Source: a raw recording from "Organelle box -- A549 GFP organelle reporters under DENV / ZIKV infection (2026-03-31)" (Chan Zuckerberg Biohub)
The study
Live A549 human lung adenocarcinoma cells, each well carrying one GFP-tagged organelle marker, were filmed in 3D on a spinning-disk confocal under Dengue virus infection, Zika virus infection or no infection (two control wells).

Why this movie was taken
It is one field of many in a collection comparing organelles across these conditions, not picked for what it shows. This is an uninfected control, well B2. Left panel: GFP-tagged TOMM20, a mitochondrial outer membrane marker, in grey, as a maximum projection that may not span the cells' whole depth (gamma 0.7; the brightest parts can saturate). Right panel: label-free phase of the same field, one plane. The archive's machine-predicted nucleus and membrane channels are not shown. There are only 4 frames, at 0, 6, 12 and 18 h after the first; cells can move, divide or detach unseen between them. Filming began a few hours after virus was added to the infected wells. Scale 0.352 µm per pixel. Contrast is fixed; bleaching, drift and focus are uncorrected. Fields of one well may overlap.

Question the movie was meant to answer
Without virus, how do the mitochondrial marker and the cells' number, shape and arrangement look over 18 h, as a baseline for the infected wells?

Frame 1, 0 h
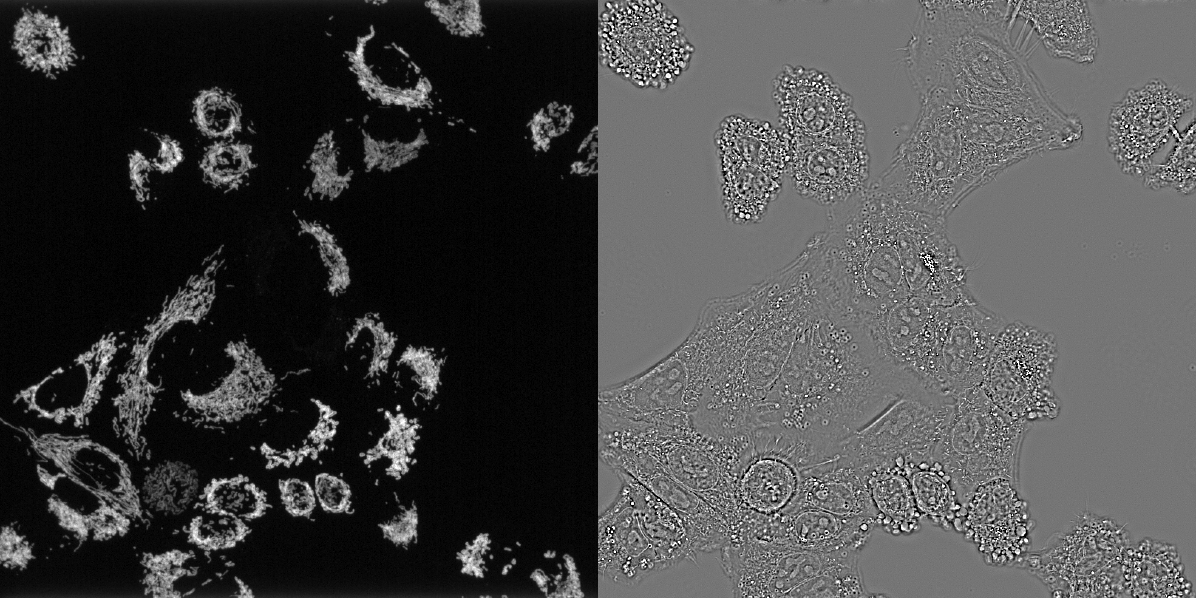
These are A549 cells, epithelial cells from a lung adenocarcinoma that divide, crawl and stick together in loose islands. GFP-TOMM20 marks the mitochondrial outer membrane, where TOMM20 serves as a receptor for proteins being imported. Mitochondria constantly fuse and divide, and microtubule motors place them, usually around the nucleus. In other work, dengue and Zika viruses disturb this balance, with elongation or fragmentation reported depending on the virus and cell type (PMC7381349), so this virus-free well shows how much variation is normal.

The cells already vary widely. Many flat, spread cells in the island carry long tubules, aligned with the cell axis where the cell is stretched, or gathered in a crescent to one side of the nucleus; two flat cells toward the island's right instead hold short, thick, beaded mitochondria. Other cells, mostly compact ones at the island's edge or outside it, are covered in refractile beads. Some beads bulge beyond the cell outline, so they may be surface blebs as well as lipid droplets or lamellar-body-like vesicles. One smooth, round cell, about 19 µm across, has dim mitochondria scattered throughout, which suggests mitosis; the small paired cells nearby may be recent daughters. Some cells in the island's middle have almost no signal, probably because marker expression is uneven rather than because mitochondria are missing. Short mitochondria and rounding therefore occur here without virus.

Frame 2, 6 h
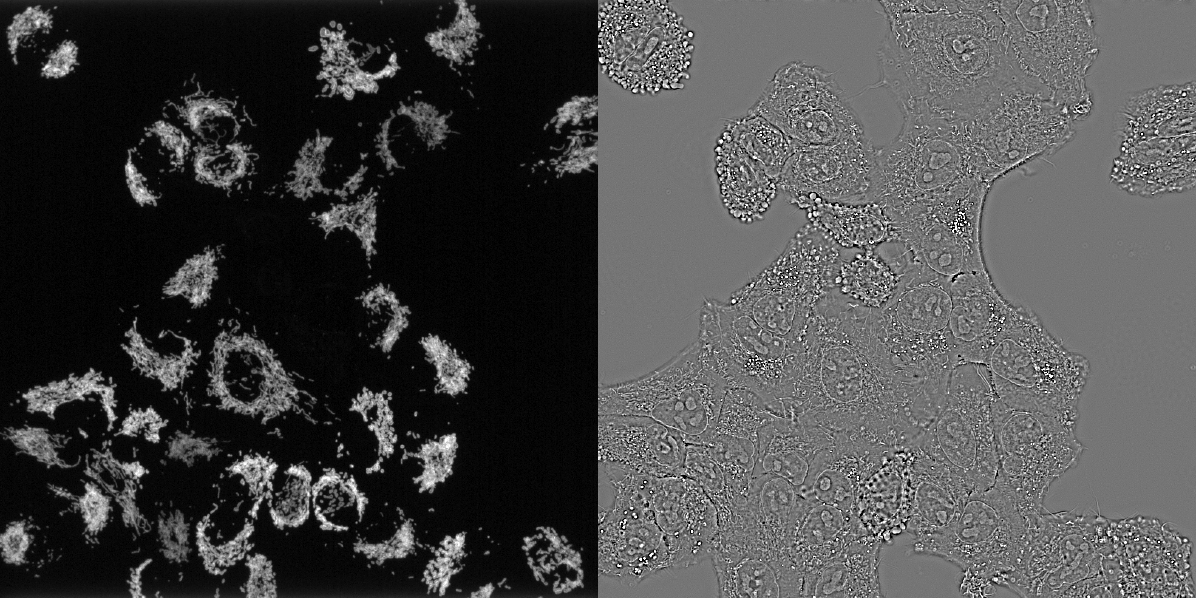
The island is growing and packing closer, through division and spreading: cells now cover about 69% of the field, up from 61%, and the upper cluster of four, apart at 0 h, now touches it. The smooth, round cell has gone; two flat neighbours with similarly low TOMM20 now lie where it was, which supports the earlier reading of mitosis, although the division itself went unseen. The long network of the stretched cell has given way to two shorter ones beside adjoining nuclei, probably another division. Where the cluster meets the island, two small granular cells without signal sit together, perhaps daughters of an unlabelled cell. The isolated upper-left body now shows two nuclei pressed together with a mitochondrial mass outside each, so it holds unseparated daughters or is binucleate.

The compact, granular state looks partly reversible. The upper pair, one of the small paired cells and the cell beside it have flattened and show fewer granules, while the other small cell stays packed, so granularity probably reflects incomplete spreading, whether the granules are blebs or stored vesicles.

Mitochondria rearrange too: in the central cell, probably the one that held a crescent, tubules now encircle the nucleus and reach outward. In a flat cell at the island's top, many mitochondria have become round, some about 2 µm across, with bright outlines and dark centres, suggesting swelling or ring formation. The cause is unclear, but it occurs here without virus.

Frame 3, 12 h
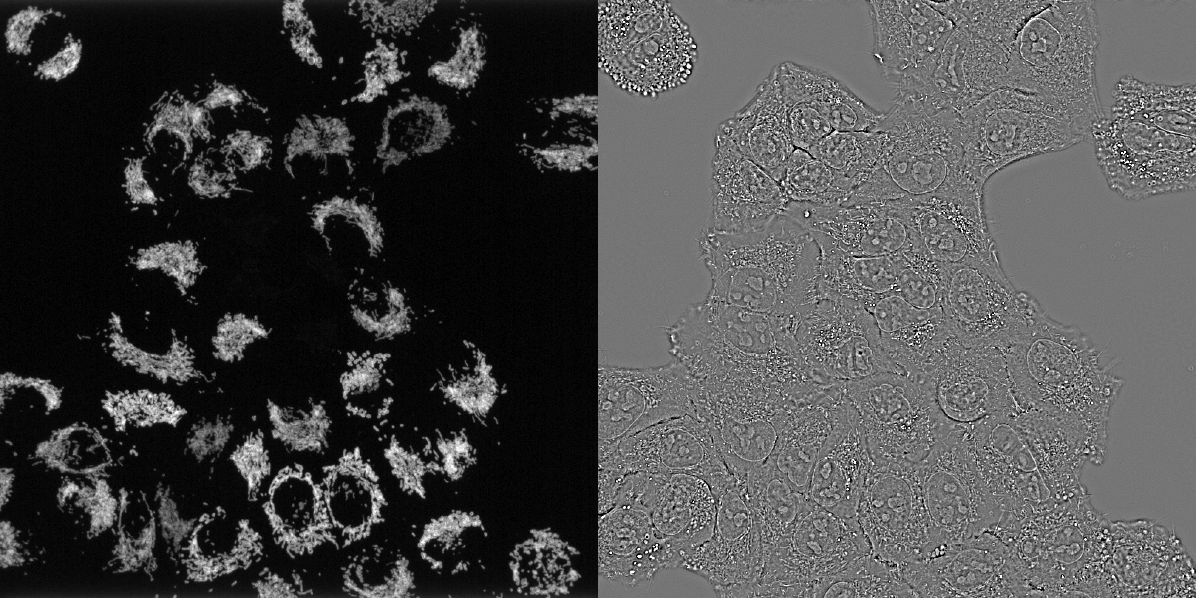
The cells are knitting into one continuous sheet that covers about 75% of the field. The upper cluster, already touching the island at 6 h, has widened and now holds six nuclei instead of four, so at least some of its growth is probably division. The small gap at the island's lower margin has filled, and the right edge has crept outward.

The granular state again proves reversible. The two unlabelled granular cells have given way to flat ones, the granular left edge of the upper cluster has flattened, and in the lower island the second of the small paired cells has flattened beside its partner. In both partners mitochondria that had lain over the nucleus now form an open ring around it, probably because flattening leaves little cytoplasm there. Their TOMM20 signal is nearly three times that at 0 h, consistent with growth through interphase, although overlap in compact cells would hide some signal. The isolated upper-left body remains granular, especially at its rim.

The central cell's broad network is gone; two compact networks of similar brightness, each with roughly half its total signal, lie nearby, probably daughters, though migration could also explain this. At the island's top, bright-rimmed mitochondria are less conspicuous but persist at the margins of two neighbouring networks, perhaps inherited by daughters of the earlier cell. A beaded network persists near the right side, probably in the same cell, so short mitochondria can last hours without virus.

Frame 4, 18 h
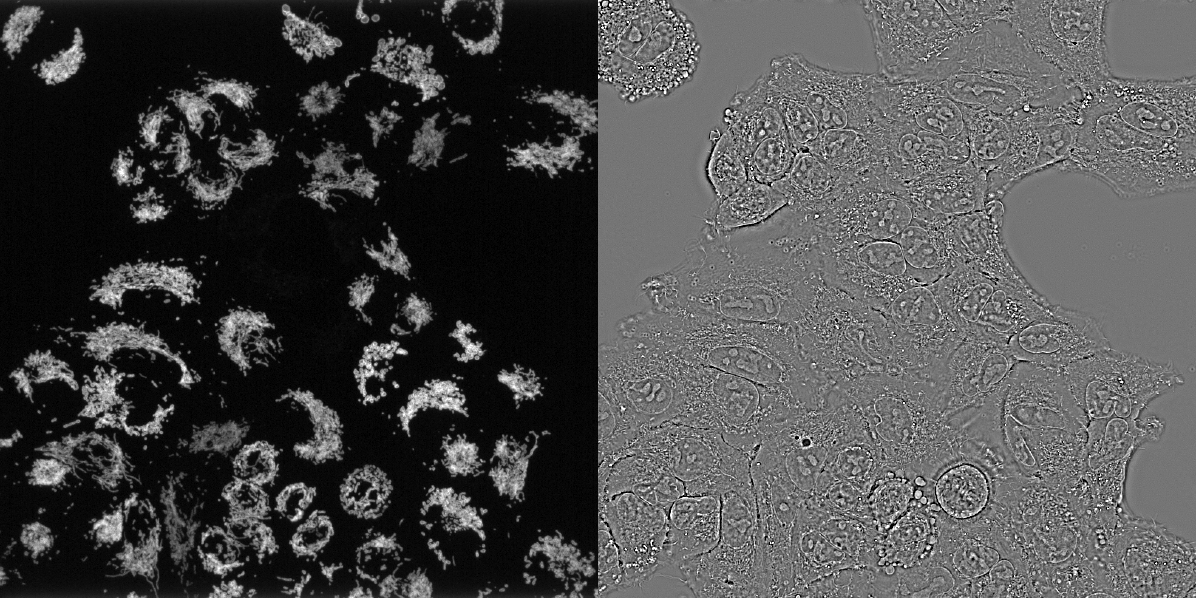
Division and spreading continue, and the sheet now covers about 82% of the field. The separate cells at the right have joined the upper island, the left margin has advanced, and only the granular upper-left body, still with two nuclei, stands apart. The upper cluster has risen from six nuclei to eight, twice the four it began with, so its cells have probably divided about once in 18 h, though migration cannot be excluded.

In the lower sheet, a newly rounded cell about 19 µm across carries short, separate mitochondria throughout its periphery. It is probably mitotic: in other work, Drp1-driven fission at mitosis helps share mitochondria between daughters (PMC8595210). Beside it sit two small, granular cells with curled mitochondria, likely recent daughters. They lie where one of the two open-ringed cells had been, and the rounded cell lies where its partner was. The likeliest reading is that the small pair seen at 0 h grew, spread and reached its next division nearly in step. The two dim cells, probable daughters of the first rounded cell, remain flat and dim.

Bright-rimmed mitochondria with dark centres are again conspicuous in two cells at the island's top, where they have been visible since 6 h, and also fill the long-beaded cell near the right side. The state therefore seems to persist rather than flare briefly. Nearby cells keep long tubules in crescents, suggesting a cell-specific state rather than a field-wide response. Rounding, fragmentation and swollen-looking mitochondria alone would therefore not indicate infection.

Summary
A549 cells build an epithelial sheet by dividing, spreading and adhering, and each cell keeps rearranging its mitochondria as its shape and division state change. At 0 h the cells form a loose island with separate, granular cells around it. A rounded cell with dispersed mitochondria is followed by two similarly dim flat neighbours at 6 h, so it probably divided. By 6 h the upper cluster touches the island, and by 12 h most compact, granule-covered cells have flattened. The cluster's nuclei go from four (0 and 6 h) to six (12 h) and eight (18 h), the clearest sign of proliferation. In the lower island a small pair, probably sisters at 0 h, spreads by 12 h; at 18 h a rounded, probably mitotic cell and two small granular cells lie in its place. The right-hand cells have joined by then too.

Most labelled mitochondria stay beside or around the nucleus, often as a crescent and sometimes as a ring or stretched network, probably positioned along microtubules. Long tubules dominate in many cells, whereas a few carry beaded or swollen-looking organelles, at the island's top from 6 to 18 h and near the right most clearly at 18 h. These differences between neighbours argue against one shared, field-wide response.

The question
Partly answered. Without virus, labelled cells rise from roughly 33 to 55 by eye (0 and 18 h), cell cover rises from about 61 to 69, 75 and 82% of the field, and isolated or compact cells become fewer. Two other control fields, one in each well, also fill in (61 to 88% and 51 to 72%). TOMM20 stays mostly perinuclear and broadly tubular; the mean brightness of labelled mitochondria is steady, with no obvious field-wide fragmentation. Rounding (0, 18 h), short mitochondria (all frames) and ring-like ones (6, 12, 18 h) belong to the range seen without virus. An infection effect should therefore be judged by how many cells show a state, not by its presence. Six-hour gaps, cells entering the field and unlabelled cells prevent precise growth rates, sure lineages or a well-wide mitochondrial baseline. No infected well is shown, so nothing here tests a viral effect.

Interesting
1. Mitochondria in single cells become bright-rimmed with dark centres, some about 2 µm across, and at the island's top the state persists from 6 to 18 h, perhaps passing to daughters. This could mean swelling, cup or ring shapes, or an effect of excess GFP-TOMM20; in other work, most uncoupled mitochondria that look like rings are really indented spheroids (PMC5762872). The appearance is fairly sure, the cause is not. Test with higher-resolution 3D imaging, a matrix marker, a membrane-potential dye and untagged cells; lower light dose would test phototoxicity.

2. Granules are densest in compact or isolated cells and become less conspicuous as several flatten (0 to 12 h), then cover two new small cells at 18 h. Some bulge beyond the cell edge, so they may be surface blebs taken up again as cells respread after division; stored lipid vesicles are the alternative. The association is moderately sure. Test with a membrane dye, a lipid-droplet dye and a lamellar-body marker.

3. The granular upper-left body holds one mitochondrial mass at 0 h, but two closely pressed nuclei with a mass outside each from 6 to 18 h. It is therefore either two daughters that stayed together or a binucleate cell after failed cytokinesis. Two nuclei are fairly sure; whether a membrane separates them is not. Test with the archive's membrane prediction and faster filming.

